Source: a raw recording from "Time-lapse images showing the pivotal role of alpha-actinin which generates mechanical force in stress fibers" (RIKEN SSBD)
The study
The authors use mouse C2C12 myoblasts expressing either an shRNA against all four isoforms of the actin crosslinker alpha-actinin (a knockdown, not a knockout) or a non-targeting control shRNA. They record stress fibers by confocal time-lapse, GFP-actin by FRAP, and cell migration by phase contrast.

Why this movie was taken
It is one of a set of single-cell migration recordings, made with knockdown and control cells on fibronectin-coated glass or 2.3 kPa polyacrylamide gel so that the conditions can be compared. This one shows knockdown on glass, with cells seeded sparsely and grown overnight. Grey is phase contrast (Nikon BioStation IM, 37 °C, 5% CO2); there is no fluorescence. Single panel, 25 frames, 10 min apart, 0 to 240 min; 0.441 µm per pixel, field 353 x 265 µm. No stimulus or drug is recorded. Seven focal planes 2 µm apart were taken; one, the sharpest overall, is shown throughout. Contrast is fixed, so bright halos can clip; drift and background are uncorrected. Stationary blurred rings or shading, and brightness changes across the whole field, are probably instrumental (inferred).

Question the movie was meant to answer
How do the shape and position of an alpha-actinin knockdown cell on glass behave over 4 h, for comparison with control cells and with the soft gel?

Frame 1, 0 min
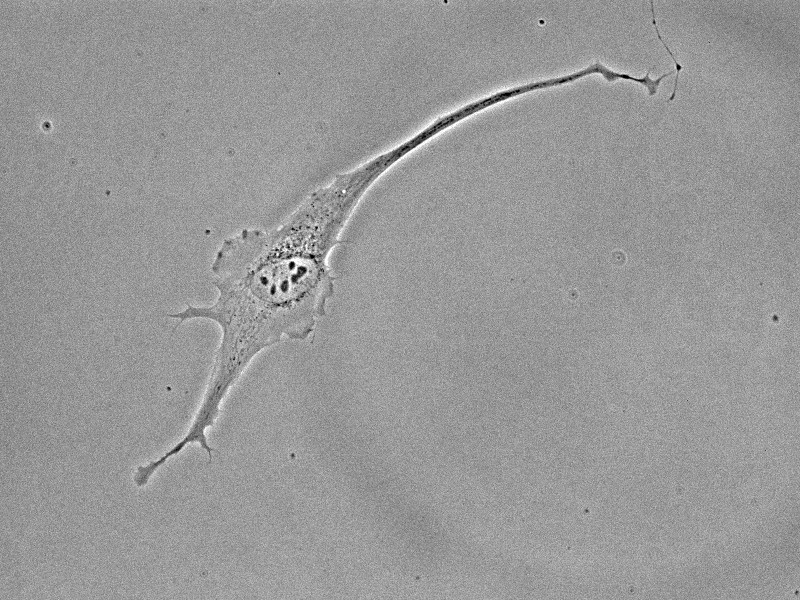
This is a single C2C12 myoblast crawling on rigid, fibronectin-coated glass. Such a cell normally migrates by polymerising actin to push out lamellipodia, anchoring them through integrin adhesions, and pulling its body forward and its rear free with myosin II. Alpha-actinin crosslinks actin filaments in stress fibers and helps tie them to adhesions, so knocking down all four isoforms tests whether the cell can still coordinate protrusion, traction and rear release. Phase contrast reports thickness and outline, so actin and adhesions are inferred here.

The cell is well spread, in interphase and apparently healthy: its flat nucleus has an intact outline and several dense nucleoli, with granules, probably vesicles and mitochondria, gathered mostly on the side facing the longest process. It is strongly elongated, about 290 µm tip to tip, but has no single dominant front. Small lamellae with thickened, probably ruffling edges flank the nucleus on both sides, a spiky branch leaves one flank, and a shorter arm ends in a small spread tip. The opposite process, roughly 150 µm long, is narrow, thick and gently curved. Its small spread end is already joined by a fine bridge to a thin strand entering from outside the field, perhaps a neighbour's process or a retraction fibre. The process could be an unreleased tail or an extending arm; one frame cannot say which, nor attribute the shape to the knockdown without controls.

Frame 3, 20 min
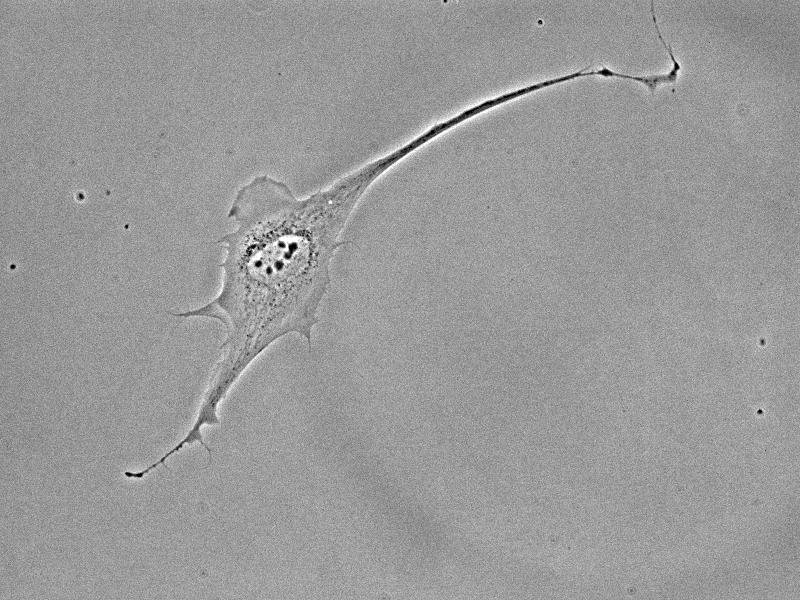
The cell is starting to favour one front: the lamella beside the nucleus on the flank away from the curve has pushed out into a broad, thin fan, most likely by branched actin polymerisation. The nucleus has shifted about 10 µm the same way in two similar steps, so the cell body is following, probably pulled by actomyosin. Four-isoform knockdown has therefore not prevented lamellipodial protrusion or nuclear movement here.

Elsewhere the edge is giving way. The opposite flank has drawn in to concave margins between spiky corners, as happens when membrane retracts between persisting adhesions. Within the first 10 min the short arm's spread tip collapsed to a compact end on a beaded thread, yet that end stays anchored. The long process has thinned and its outer bend straightened, suggesting tension, but it has not shortened. Instead its spread tip has crept about 10 µm along the fine bridge until it sits on the node of the outside strand, thickening a contact that could add anchorage.

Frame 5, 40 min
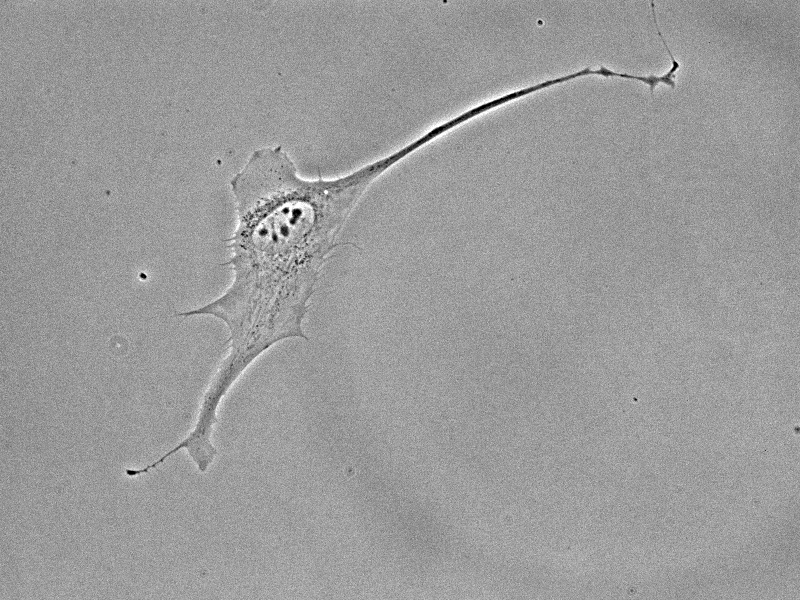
The cell keeps advancing behind its fan, but now also protrudes at the opposite end, so its polarity is not settled. The fan has gained about 12 µm, becoming more angular, and the nucleus has followed by about 14 µm in two steps. Its nucleoli keep their arrangement, so the nucleus is being carried forward without obvious rotation. Nuclear advance is thus matching edge advance, as expected if actomyosin or microtubule motors couple the nucleus to the front.

The short arm, which seemed to be giving way, has grown a small lamella beside its anchored thread, starting by 30 min and spreading further by 40 min. Its collapsed tip therefore did not commit that end to becoming a released rear. The flank facing the curve has drawn in further near the nucleus, leaving fine spikes that are probably retraction fibres on persisting adhesions. With the long process still anchored and the short arm lengthening, the cell is stretching as it moves; whether crosslinker loss contributes needs the control cells.

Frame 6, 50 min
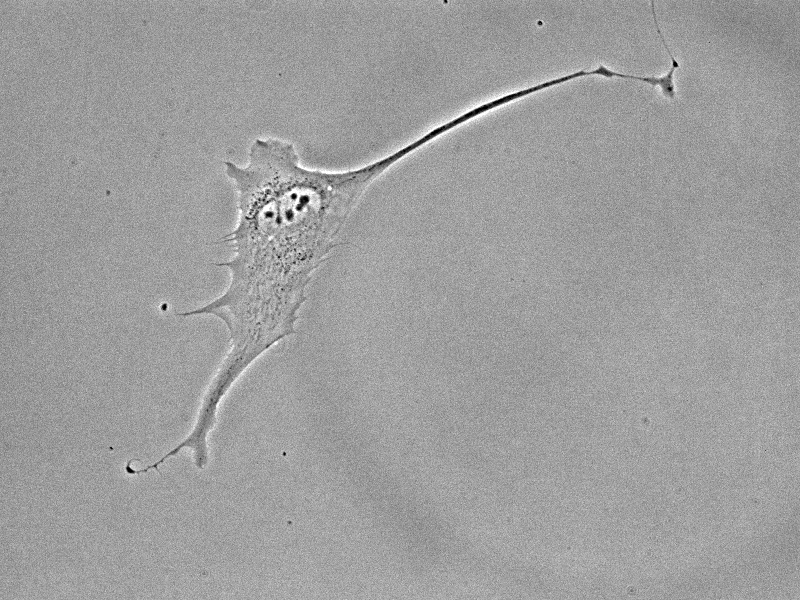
The cell body keeps moving toward the fan, but the leading edge now advances unevenly. One lobe pushes out about 4 µm and the fan's outer corner extends as a separate point, while the margin between them draws back into a notch. Actin-driven protrusion and retraction are probably competing along the same edge. The nucleus moves about 7 µm, so it is closing on the front rather than just keeping pace. It also gains an indentation on its front-facing side, perhaps pressed in by cytoskeletal bundles or crowded organelles; a nuclear fold coming into focus could look similar.

Behind it, the corner on the flank facing the curve retracts about 6 µm, showing that local rear withdrawal still works. The short arm's new lamella narrows, so that protrusion has stalled. Its thread curls near its end, suggesting local slack, though the end stays put. The long process barely shortens, its tip gathering into a compact pad, so it remains anchored.

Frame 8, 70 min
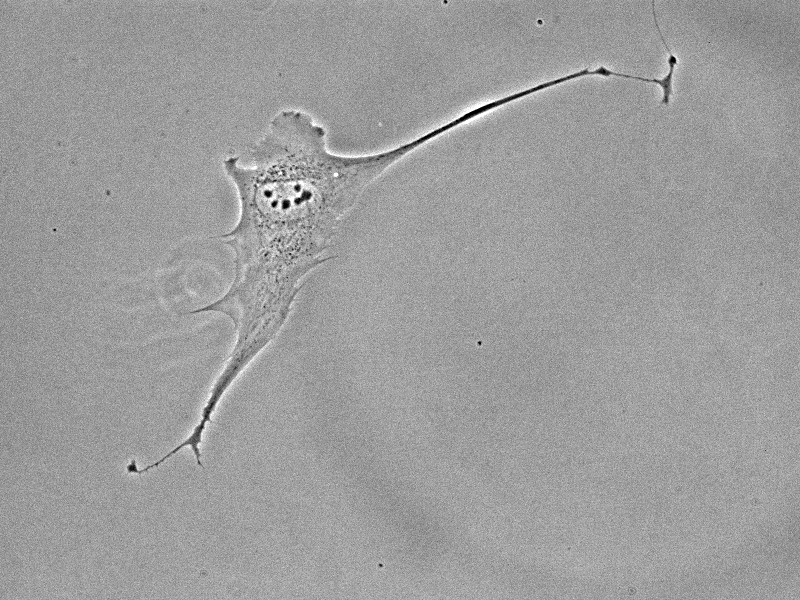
The cell is committing more strongly to the fan as its front, and the edge now outpaces the nucleus. The fan's tip advances about 12 µm and the nucleus about 5 µm, reopening the gap that had been closing at 50 min. By 70 min protrusion has also shifted toward the long process: the fan's sharp outer corner at 60 min is gone, and its dark, probably ruffling, margin lies on the process side. The nucleus turns roughly 20° in the plane, its nucleoli turning with it, and its indentation fades, so that deformation was reversible. The nucleus is probably responding to a changed balance of cytoskeletal forces.

The opposite end is becoming the rear. The short arm's lamella collapses to a spike by 60 min and the arm narrows, while its curled thread straightens, consistent with renewed tension. Both flanks smooth into concave arcs between fewer spikes, suggesting contractility persists despite the knockdown. Neither end releases; the long process's tip pad only narrows.

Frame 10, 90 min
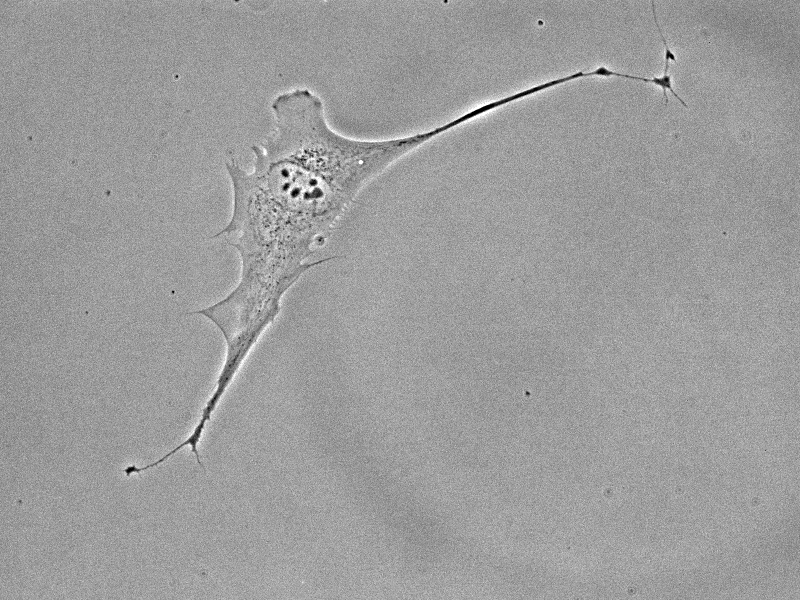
The cell body is still advancing, but the front is narrowing and veering toward the base of the long process. The fan tip advances about 9 µm in two similar steps, and the nucleus follows by only about 6 µm, turning its path toward the process as it does so. The concave margin joining the fan to the process moves outward about 8 µm, and granule-containing cytoplasm widens the root. The cell is therefore moving into its own long process, which makes that process look less like a simple trailing tail. The fan's outer side breaks into small notches, so protrusion is being concentrated at its tip, probably through local Rac and Arp2/3 activity.

The nucleus turns a further 30° or so, mostly after 80 min, with its nucleoli turning together. This suggests off-centre forces from actomyosin or microtubule motors. The flank facing the curve draws in behind short, comb-like spikes, probably retraction fibres. The process tip gathers into a compact node with new fine spikes, but both ends remain anchored, so the rear arm thins rather than releases.

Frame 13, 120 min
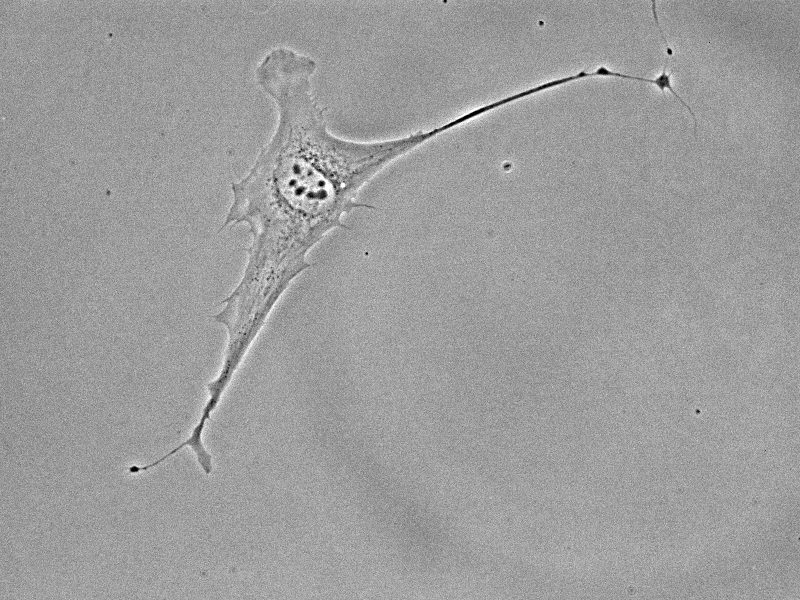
The cell is protruding faster than it can bring its body along, so its front is becoming a stalk with a spread head. The fan tip advances about 19 µm, only slightly before 100 min and mostly between 100 and 110 min, while the nucleus makes almost no net progress. Leading-edge actin assembly has thus temporarily uncoupled from nuclear transport, perhaps because the anchored ends hold the body back. Membrane behind the head draws in, leaving small spikes, so adhesion is probably strongest near the tip.

The nucleus turns about 30° further by 110 min, then swings partly back with its nucleoli, suggesting shifting cytoskeletal forces rather than steady rotation. The flank corners retract by roughly 10 µm, so contractility still works locally.

The short arm was called a rear too soon: a side spike at its branch point grows into a small lamella by 120 min. The apparent move into the long process has also stalled, as its root margin no longer advances. Both ends remain anchored.

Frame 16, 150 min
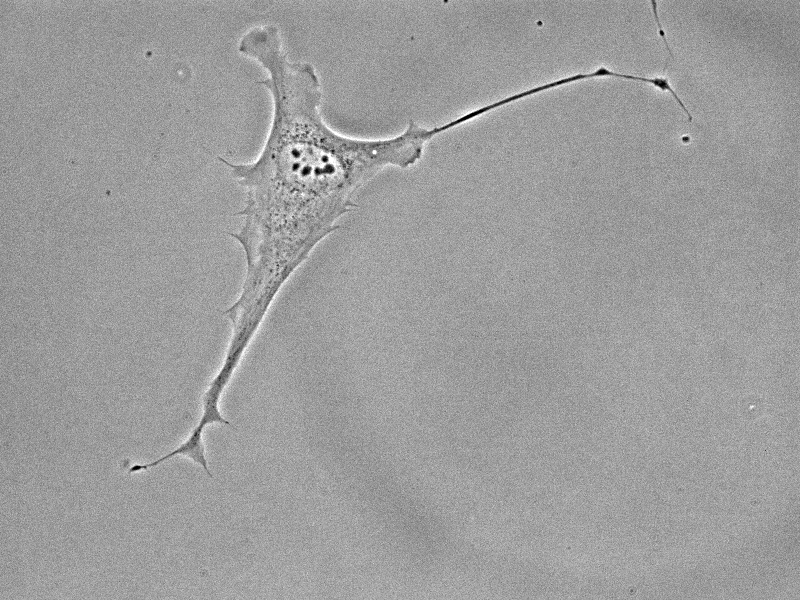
The cell has split its protrusive effort among several sites, so it pulls against itself instead of settling on one front. The stalk's tip still advances about 14 µm, but its head narrows as the process-facing side retracts into spikes by 130 min. A ruffled lobe stands farther back on that side by 150 min. A second front opens at the long process's root: small spikes by 130 min, then a lamella with a dark, probably ruffling margin by 150 min. A bright vesicle-like granule moves about 20 µm toward it, well beyond the nuclear shift, suggesting cytoplasmic flow or motor transport. The stall there at 120 min was therefore temporary.

The nucleus moves again, about 10 µm in steady steps, and turns roughly 20° by 140 min, so its uncoupling from the edge was transient. The short arm's lamella spreads into a web between spikes, reinforcing that end. Both ends hold, although the outside strand thins at the long process's node, so that node probably has its own attachment to the substrate.

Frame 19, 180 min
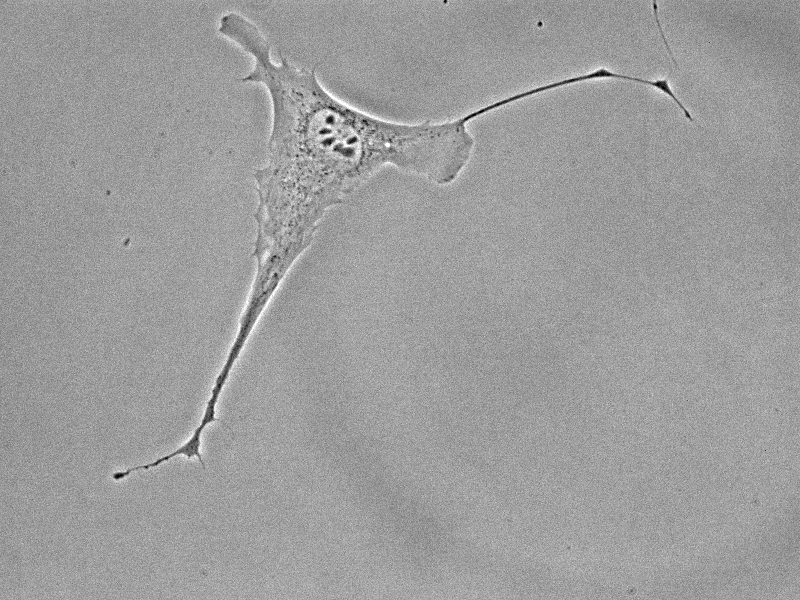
The cell is shifting its main drive to the front at the long process's root. That lamella advances about 20 µm, in two bursts around a slower step at 160–170 min, with the last burst largest. It broadens into a thin, granule-poor fan typical of branched-actin protrusion and overtakes the base of the process. The old stalk veers outward about 15 µm but narrows, and its process-facing lobe collapses, suggesting competition for shared protrusive resources.

The nucleus advances about 15 µm, slowing and curving toward the new fan, and turns roughly 35° with its nucleoli. The bright granule follows only until 160 min, so sustained flow carrying it into this lamella is unlikely. The outer flank corner retracts about 15 µm, so contractility persists.

The short arm's web shrinks and its thread becomes more beaded. Its terminal node creeps outward about 8 µm, so that end is not strictly fixed. The outside strand no longer visibly reaches the long process, yet the process tip holds, strengthening the case for its own attachment.

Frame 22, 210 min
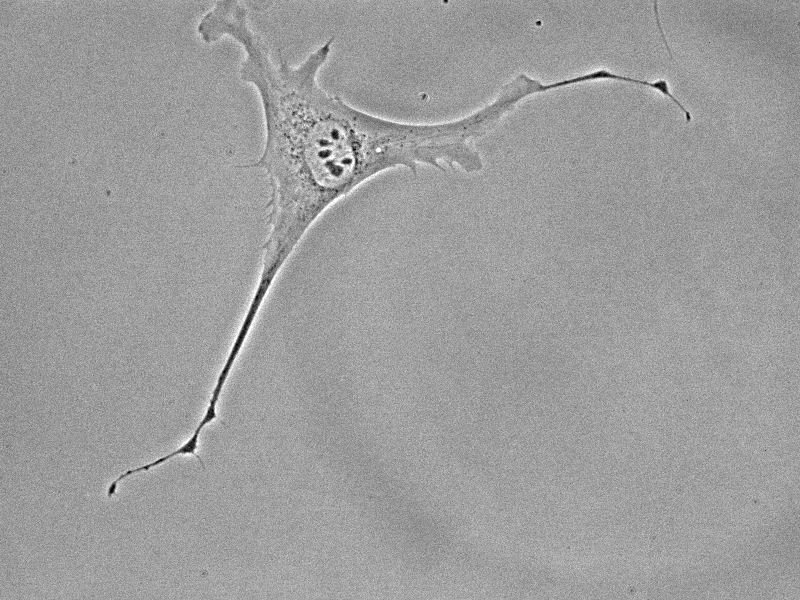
The cell is now reinvading its long process, with the anchored thread apparently serving as a track. The root lamella becomes square by 190 min, then splits: the part on the process advances about 37 µm, fastest at 190–200 min. The free corner collapses into spikes by 200 min and partly respreads by 210 min. Protrusion is probably favoured where the process already provides adhesion and a path for supply. Faint lines along the new arm could be actin bundles or elongated organelles.

The nucleus does not follow. It shifts about 8 µm away from the old stalk, mostly by 200 min, and turns roughly 20° with its nucleoli, so its curve toward the fan did not last. Opposing pulls are likely: the stalk still extends, its forked head reaching the field edge, and a side spike near its base lengthens.

The inner flank tightens into a smooth arc and the short arm's root narrows, consistent with persistent contractility. The short arm's terminal node spreads briefly at 190 min, recompacts and creeps outward again; neither distant end releases.

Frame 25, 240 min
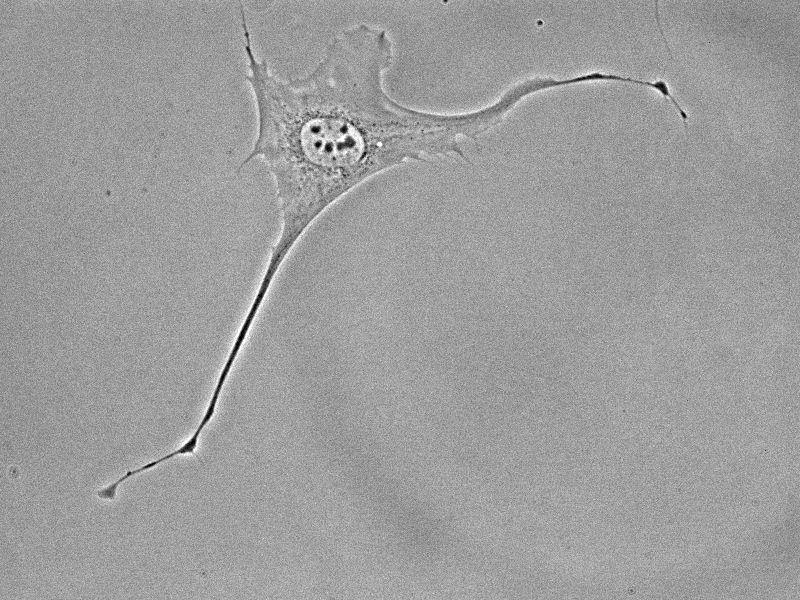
The cell has switched fronts again: it abandons the old stalk and rebuilds a lamella from the neighbouring side spike. The spike broadens and gains a ruffling lobe on its process-facing side by 220 min, fusing into one thin, granule-poor fan by 230–240 min, with its process-facing edge about 30 µm farther out. Meanwhile the stalk narrows to a beaded thread that leaves the field, so its attachment probably persists. This reciprocal timing supports competition for protrusive resources, though local loss of adhesion could also collapse the stalk.

The nucleus responds to the new front: after standing still until 220 min it moves about 7 µm toward the fan and turns about 70° with its nucleoli, mostly after 230 min, reversing its earlier sense of rotation. That suggests an abrupt change in force balance.

At the long process's root the free corner withdraws into spikes. The thicker cytoplasm creeps about 10 µm farther along the process by 230 min, then slips back a few micrometres and flattens, so reinvasion stalls as the new fan grows.

The short arm's terminal node spreads into a tiny lamella. Neither distant end has released by 240 min, despite visible local retraction; linking that to the knockdown needs the controls.

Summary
This C2C12 myoblast moves by extending actin-driven lamellae, holding on at adhesions and drawing its body forward, probably with myosin II. From 0 to 90 min it formed a fan beside the nucleus, and the nucleus followed. By 120 min the front had run ahead as a stalk while the nucleus nearly stopped. The nucleus moved again by 150 min as a second lamella opened at the long process's root. That lamella became the main front by 180 min, and cytoplasm spread along the process by 210 min. The stalk then thinned to a thread, a new fan grew beside it by 240 min, and the nucleus turned back toward that fan. The flanks kept retracting into concave arcs, consistent with persistent contractility. Both distant ends stayed attached, so the rear arm lengthened and thinned as the body left. Protrusion, nuclear transport and local retraction all continued, but repeated front switching and unreleased ends probably kept the cell stretched and multipolar.

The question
Partly answered. The nucleus was displaced about 64 µm by 180 min (compare 0, 50, 90 and 180 min); it then backed off about 8 µm and regained that by 240 min, with no net gain. The cell changed from a long spindle to a three-armed form. Its distant tips were about 290 µm apart at 0 min and 305 µm at 240 min, while the nucleus-to-short-arm-tip distance grew from about 110 to 185 µm. The cell therefore translocates its body on glass without releasing its tail. That is not peculiar to the knockdown: in two control recordings on glass, three nuclei moved roughly 25, 25 and 85 µm over 4 h, one cell stayed multipolar with long-lasting arms, and the farthest-moving cell drew a long thread behind it without releasing it. In lung fibroblasts lacking only alpha-actinin-4, cells made twice as many protrusions without a main lamellipod and migrated less (PMC2978680), which would fit the front switching here, but this cell alone cannot show that alpha-actinin loss causes it. Its knockdown level is not measured, and the effect of stiffness needs the soft-gel recordings.

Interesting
1. Cytoplasm reinvades the thin, anchored process (180–230 min), then stalls as the new fan grows. The process may serve as a track, perhaps through retained adhesions and microtubules. The reinvasion is clear; the cause is a guess. Image paxillin and microtubules, then sever the process by laser before the lamella reaches it.

2. The short arm's tip collapses to a node by 10 min, creeps outward about 14 µm between 90 and 240 min, mostly after 150 min, and respreads. Distant tips may thus protrude semi-autonomously, resisting rear release. The movement is fairly certain; autonomy is not, and a control cell's arm also beads and respreads, so the knockdown need not be the cause. Locally photoactivate or inhibit Rac at the tip, and track adhesion turnover.

3. The nucleus turns repeatedly with its nucleoli, including about 70° mostly after 230 min with only about 7 µm of displacement. Shifting actomyosin pulls or microtubule motors could drive this. The rotation is well supported by the nucleolar pattern; the mechanism is open. One control nucleus also turned by about 80°, so rotation does not require alpha-actinin loss. Compare rotation rates in more controls, with faster imaging and after disrupting LINC complexes, dynein or myosin II.

